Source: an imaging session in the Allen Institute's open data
# A slow brightening of motor cortex jammed a brain-computer interface on

For fifteen minutes in the middle of this session, a mouse succeeded on every trial of a brain-computer interface task and received very little water. A signal from its motor cortex pulled a drinking spout within reach in a second or two. But the next trial could not start until the same signal fell quiet, and it seldom did. The animal sat through waits of up to 105 seconds, until the rule was changed.

One cause lies behind both the easy wins and the long waits. The spout was driven by a large population of neurons, and nearly all of them had slowly brightened, typically by 8%. What looks like a steep learning curve is mostly that shared rise, which may not have come from firing at all. Beneath it the circuit was doing several other things: surging just before bouts of licking, recruiting a few different cells when left idle, and switching a trio of cells on for a minute at a time.

## The circuit and the task

The cells lie 125 micrometres below the surface of primary motor cortex, in the upper part of layer 2/3, in a ten-month-old female mouse. Excitatory neurons in this layer combine input from sensory cortex, thalamus and one another, and feed the deeper cells that send commands out of the cortex. Here they made the calcium indicator jGCaMP8s, which brightens when a cell fires. A two-photon microscope followed 239 cell outlines about 19 times a second. Each outline also collects light from the surrounding mesh of axons and dendrites, the neuropil. Brief signal blackouts and pauses, the gaps in the figures, removed about 6% of the imaging.

On each trial the spout withdrew and a tone sounded. A signal computed from the fluorescence, here called the command, then stepped the spout forward whenever it exceeded a threshold, and faster when it was higher. Eleven steps, about 6 millimetres, within ten seconds made a hit, and a lick then released water. After two seconds for drinking, the command had to stay below threshold for half a second before another trial could begin. The mouse made 145 hits in 167 trials over 33 minutes. Its earlier training is unknown.

In the published form of this task, one neuron controls the spout. Mice raise that neuron's activity within tens of trials, while most of its neighbours change little (Daie and colleagues, 2026, preprint). This session posed a different problem.

## 1. The whole population held the lever

No single cell controlled the spout. The rig's exact formula was not saved, but its output can be reconstructed. A weighted sum of all the cells predicted whether the command was on or off at 93% of moments in held-out stretches of the session. The plain average of the cells managed 83%, as did simply knowing the time in the session. The best single cell managed 76%, and always guessing "on" 61%. The command followed the start of each image by about 70 milliseconds.

About 160 cells consistently drove the spout in, and about 40 consistently held it back. No cell carried more than 2% of the total weight, and the driving weights outweighed the opposing ones three to one.

This arrangement decides which kinds of activity matter. In a sum of many mostly positive terms, the cells' private bursts tend to average out, while anything they share adds up. The field-wide background signal accounted for only 8% of a typical cell's fast fluctuations, but for half or more of the command's. A weak influence on every cell could therefore outweigh a strong change in any one.

## 2. The command became easy to raise and hard to lower

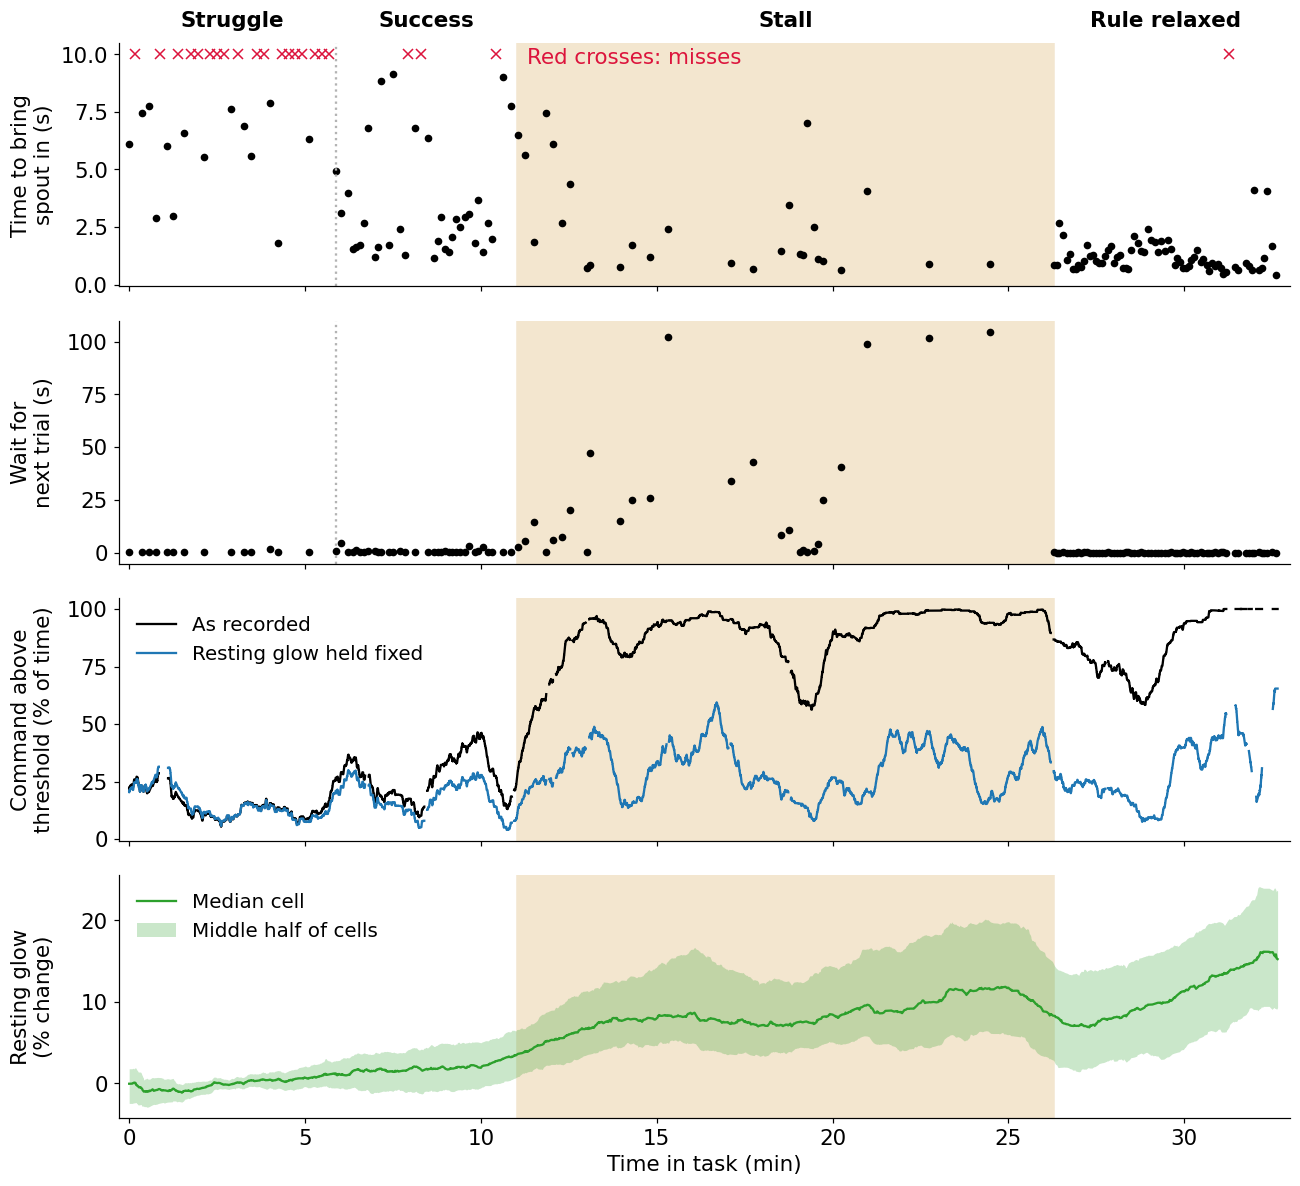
The session falls into four stretches, the first three divided by eye. During the opening struggle, the mouse hit on 14 of 32 trials, and a typical hit took 6.2 seconds. At about six minutes it abruptly began to succeed, hitting on 34 of 37 trials in a median of 2.6 seconds. Its income rose from 2.4 to 6.6 rewards a minute.

Then, from 11 to 26 minutes, the task stalled. The reconstructed command, which had been above threshold 14% of the time during the struggle, now stayed there 89% of the time. All 27 trials were hits, taking a median of 1.5 seconds. But the median wait for the next trial grew from 0.5 to 14.5 seconds, and waiting filled 81% of the stretch. Income dropped to 1.8 rewards a minute, less than when the mouse was missing most trials.

The mouse found no reliable way out. The command eventually fell by itself in 19 of the 27 waits, and four more ended during blackouts. The other four ran to the rig's time limit of about 100 seconds, including the last three in a row. The required quiet period was then cut from 0.5 to 0.05 seconds, which effectively abolished it. The mouse went on to hit on 70 of 71 trials, in a median of 1.0 second, earning 11 rewards a minute. The command stayed above threshold 84% of the time. The final success thus came from a changed rule, with the signal still stuck high.

One possible reason that the mouse never learned to lower the command is that nothing taught it to. Raising the command moved the spout at once, whereas a partial fall during the wait had no effect the animal could feel.

## 3. A slow, unselective brightening supplied most of the gain

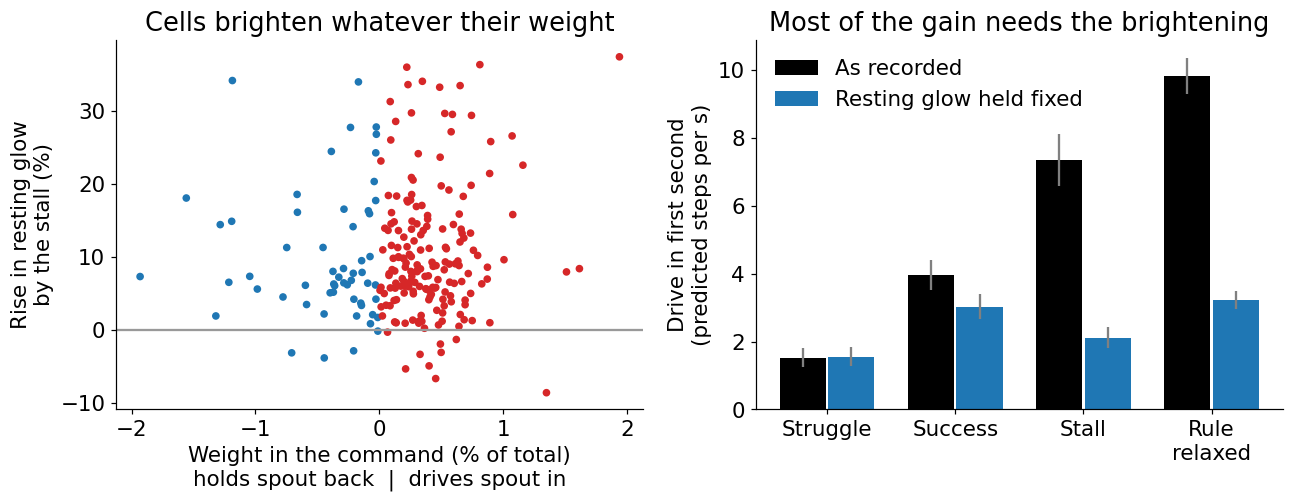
Each cell has a resting glow, the level to which its fluorescence returns between bursts. By the stall, this had risen in 226 of the 239 cells, by a median of 8%. In the final stretch it stood 11% above its starting value.

The rise took little or no account of what earned water. Cells that drove the spout brightened by 8.5%, and cells that held it back by 7.2%. The correlation between a cell's weight and its brightening was 0.05. The least active quarter of cells brightened as much as the rest. Nor did the population burst more: the average cell spent 3.5 to 3.6% of its time in large calcium transients in each of the four stretches.

Yet the resting glow accounts for about four fifths of the rise in the average command. By the final stretch, the drive in the first second of a trial had grown from 1.5 to 9.8 spout steps per second. The same activity, replayed with every cell's glow held at its early level, gives only 3.2. It also removes the stall. The command would then have been above threshold 31% of the time, leaving plenty of quiet half-seconds.

The source of the brightening is unresolved. The detector's dark level stayed steady. The estimated focal depth was about the same during the stall as during the struggle, although the tissue did drift sideways by several micrometres. Idleness alone cannot explain it, because the glow dipped only briefly when steady work resumed and then climbed again.

A gradual increase in steady firing, in the cells or the neuropil, could produce such a rise. So could a change in blood volume or in the light path, which would also explain why the bursts of active cells grew by about a tenth along with the glow. Other work shows that blood vessels alone can alter the fluorescence of an activity-independent marker by amounts comparable to real indicator signals (Yogesh and colleagues, 2025). If the cause here was of that kind, the mouse was being asked to suppress something its neurons had not produced.

## 4. Trials started faster after a reward

The breakthrough at six minutes came while the glow had risen only 2%. With the glow held fixed, drive in the first second of the trial still doubled, from 1.6 to 3.0 steps per second. This looks like learning, but it depended largely on how the previous trial had ended.

Even during the struggle, the population delivered 2.3 steps per second after a reward and only 0.7 after a miss (p = 0.002). After the breakthrough it delivered 3.1 and, on just four trials, 0.6. What chiefly changed was the mix, as the share of trials that followed a reward rose from 45% to 89%. Among those trials the remaining gain was within chance (p = 0.28), and the cells' changes bore no detectable relation to their weights.

One driving cell shows the pattern clearly. During the struggle, it rose to 31% above its background as the spout withdrew after a reward, but to only 2% after a miss. It may respond to the spout leaving the face, or to the end of drinking. One strongly opposing cell did change whatever the previous outcome, cutting its signal after the tone from 41% to 7%, but it waxed and waned throughout the session.

A fast start did not by itself secure a hit, and what set off the run of success is unknown. Averaged over the whole stretch, even the small rise in glow supplied about three quarters of the command's gain. The brain also shifted sideways by about 3 micrometres some 20 seconds beforehand and stayed there, hinting at a change of posture. And the mouse had already hit on seven of its first ten trials before slumping. Nothing here requires the selective learning seen when one neuron controls the spout.

## 5. The field surges before the tongue arrives

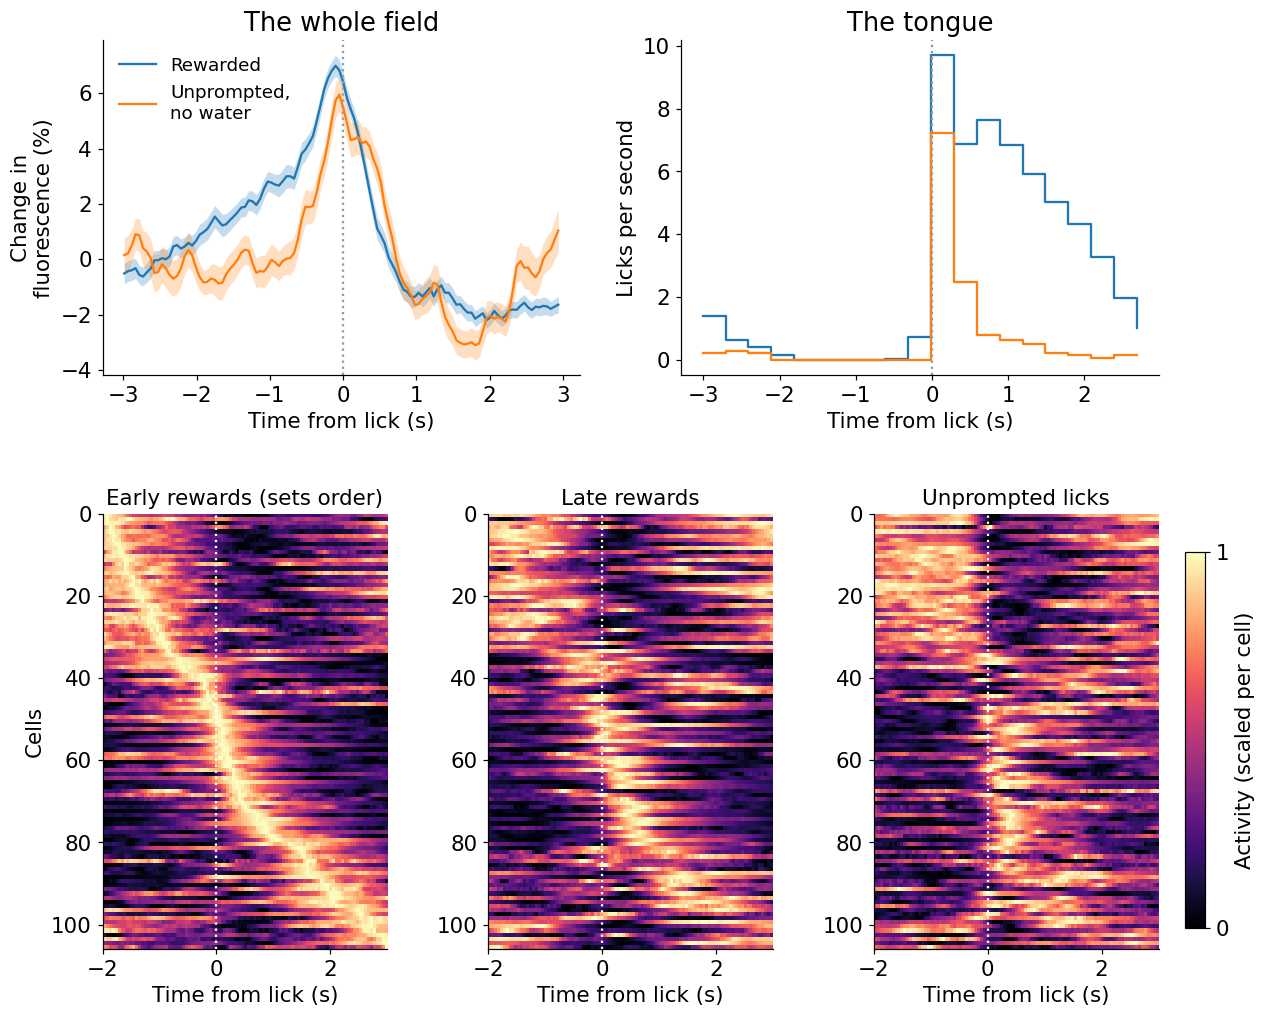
The clearest fast event shared by the field came just before licking. The average outline brightened by 7% of its resting glow, passed half that height about 0.6 seconds before the rewarded lick, and peaked 0.1 seconds before it. It then fell while the tongue was still working at more than five licks a second. This fall occurred on 112 of the 113 rewards with uninterrupted imaging, and on about two thirds it undershot the earlier level.

Some rise before reward is guaranteed, since high fluorescence is what delivers the spout. The waits between trials provide a way around this circularity. With the spout parked within reach, the mouse made 47 unprompted bouts of licking, typically of three licks. These had no tone, no spout movement and no water.

The field surged before these bouts too, by 6%, far beyond the average at random nearby times. The surge was sharper, reaching half height 0.3 seconds before contact and peaking 0.05 seconds before it. It was followed by a similar dip. The peak and the dip therefore need neither reward nor an approaching spout. Only the slower lead-in was particular to trials. The surge may accompany other movements as well, since more than half of equally large surges during the waits came without a recorded lick.

The swing was at least as large in outlines that hardly ever showed a burst of their own, which points to the neuropil. It probably reflects a broad volley in axons and dendrites as an action begins, which subsides once the licking rhythm is under way. Movement-related activity is known to be widespread in the mouse brain and strong in motor regions (Wang and colleagues, 2025). Because the jaw and tongue move before contact, the surge need not precede all movement.

This surge also raised the command. Getting ready to lick may thus have been a ready-made way to pull the spout in, although the session cannot show that the mouse used it deliberately.

## 6. Individual cells keep their broad roles around the lick

Beyond the shared surge, 106 of the 239 cells (44%) had large transients that were reliably timed to the rewarded lick. Thirty-nine were most active more than half a second beforehand, and typically fell quiet as licking began. Thirty-three peaked within half a second of the lick, and 34 peaked later. The typical average response was 13% of resting fluorescence and the largest was 86%.

These roles survived the session's upheavals. A cell's average time course in the first eleven minutes matched its time course in the last six with a median correlation of 0.73. Near-silent outlines reached about 0.4, so leftover background or motion contributes. The exact order of peaks was looser, but two thirds of the cells stayed in the same timing group. Much of the pattern also appeared around unprompted licks (median correlation 0.59). The brain shifts by 2 to 3 micrometres during licking, and some sharp dips are probably caused by this. The count allows for estimated motion, and ranges from a third to a half of the cells with the criterion used.

The likely explanation is that these cells belong to an existing pattern for pausing, starting to lick and drinking. Performance changed enormously while that pattern stayed broadly in place.

## 7. Ten cells woke up when nothing was happening

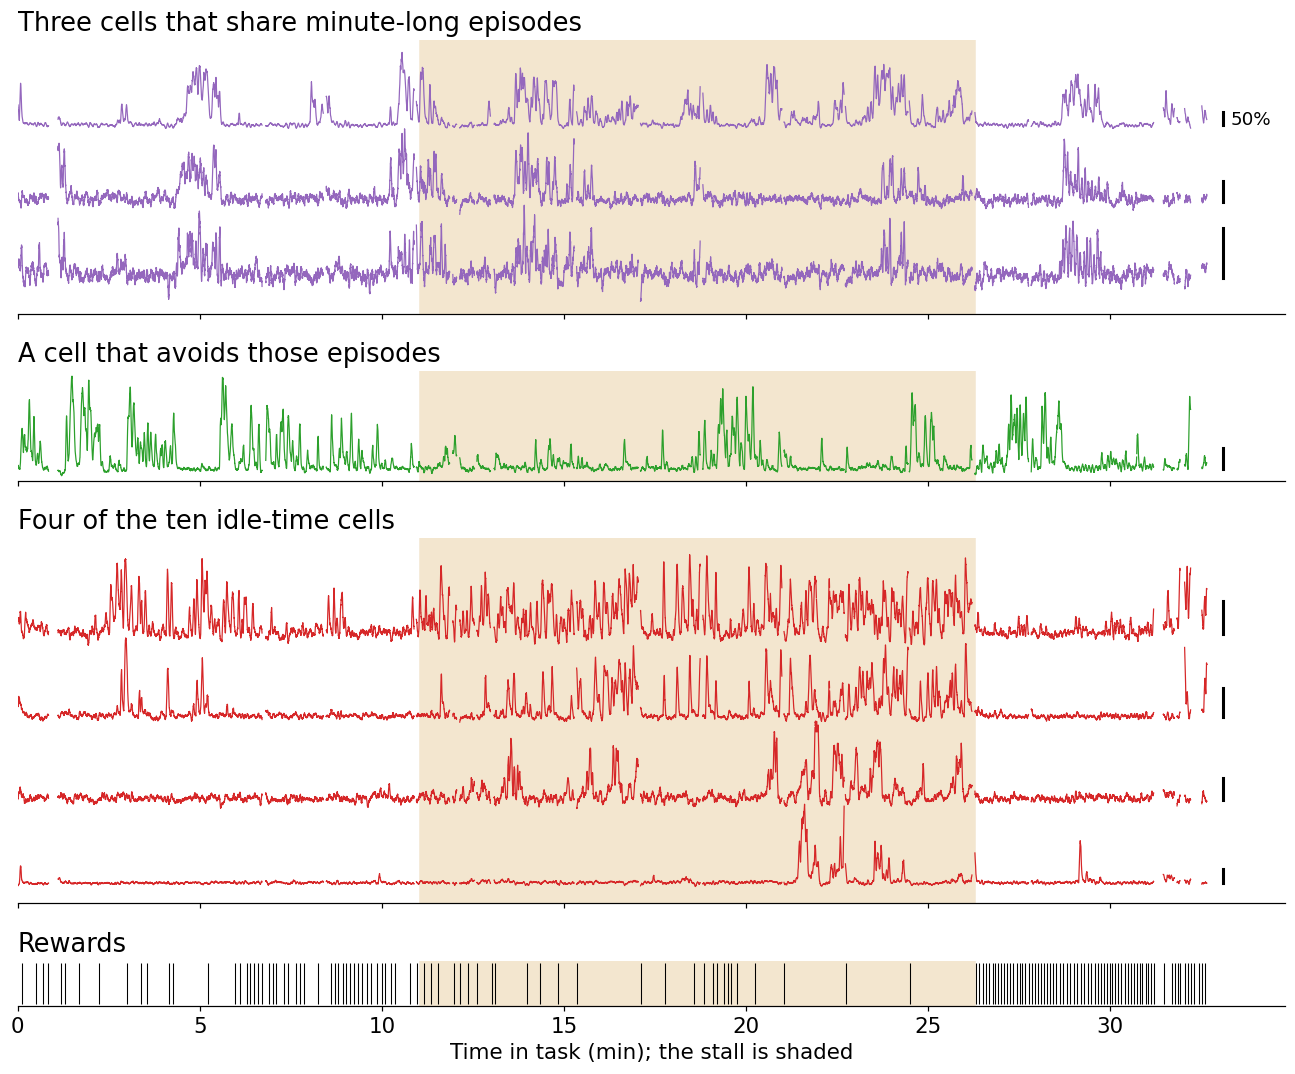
The stall left overall activity unchanged, but a small minority of cells changed sharply. Ten cells were at least three times as active in the long waits as in either stretch of steady success, although two of them are so alike that they may be one neuron. Shifting the waits to arbitrary times typically produced one such cell, and never more than five. Five other cells showed the opposite preference.

The ten idle-time cells spent about an eighth of the long waits in large transients, compared with 1 to 2% during steady work. Their signal built up with time since the last reward, from near background in the first five seconds to about 15% above it after forty seconds. When the rule was relaxed, they fell almost silent within about ten seconds.

Eight of the ten drove the spout, about the share expected by chance. Together they added roughly a tenth of the command's excess during the waits. They did not cause the stall: without them, the command would still have been above threshold for about 95% of the long waits.

It would be too much to call this a signal of frustration or elapsed time. Several of the same cells were also active during a rest period before the task, and some fired during the early run of misses. They more probably follow a posture or state that the mouse adopts when water is not coming.

## 8. A trio of cells switches on for a minute at a time

Once the shared background and motion are set aside, most cells were nearly independent. Only about 90 of some 28,000 pairs had correlations above 0.3. Among the small groups that did act together, one trio was striking for its slowness.

Its strongest member entered five long episodes of repeated bursting, each lasting 59 to 75 seconds, along with several shorter ones. Its fluorescence averaged 121% above rest in the long episodes and 16% between episodes. Two other cells joined in all five, each correlating with it at about 0.6 over five-second spans. Their frame-to-frame noise was unrelated to the strongest cell's, which argues against their being copies of it. Brain position explained no more than 3% of their variation, and the field's mean activity did not change.

The episodes appeared during failure, waiting and fast success, and ran across trial boundaries. The opposing cell whose signal after the tone fell at the breakthrough avoided them. It and the trio's strongest member were active together for only about a seventh of the time that chance would give.

That strongest member also held the spout back, and its episodes could be costly. In the final stretch, trials begun while it was on took 1.5 seconds, against 0.9 otherwise. This rests mostly on one episode, and the trio's activity did not predict trial length over the first 69 trials. The breakthrough did come about 20 seconds after the first long episode ended, which was also when the brain shifted.

A plausible guess is that the trio and the cell that avoids it represent alternative, sustained postures or patterns of movement. Local recurrent excitation could also hold a group on. Without pupil or body measurements, neither can be separated from a change in arousal.

## What this session suggests

In this one mouse, upper-layer motor cortex carried signals on three time scales: a sub-second surge before action, minute-long states in a few cells, and a shared brightening over tens of minutes. An interface that summed the population against a fixed threshold was most sensitive to the shared signals, whatever their origin. The hit rate went from 44% to 99%, while the cells' total bursting stayed constant and their roles around the lick changed little. Control requires being able to turn a signal off as well as on. The command fell promptly after most early rewards, and stopped doing so once the glow had lifted its resting level above the threshold.

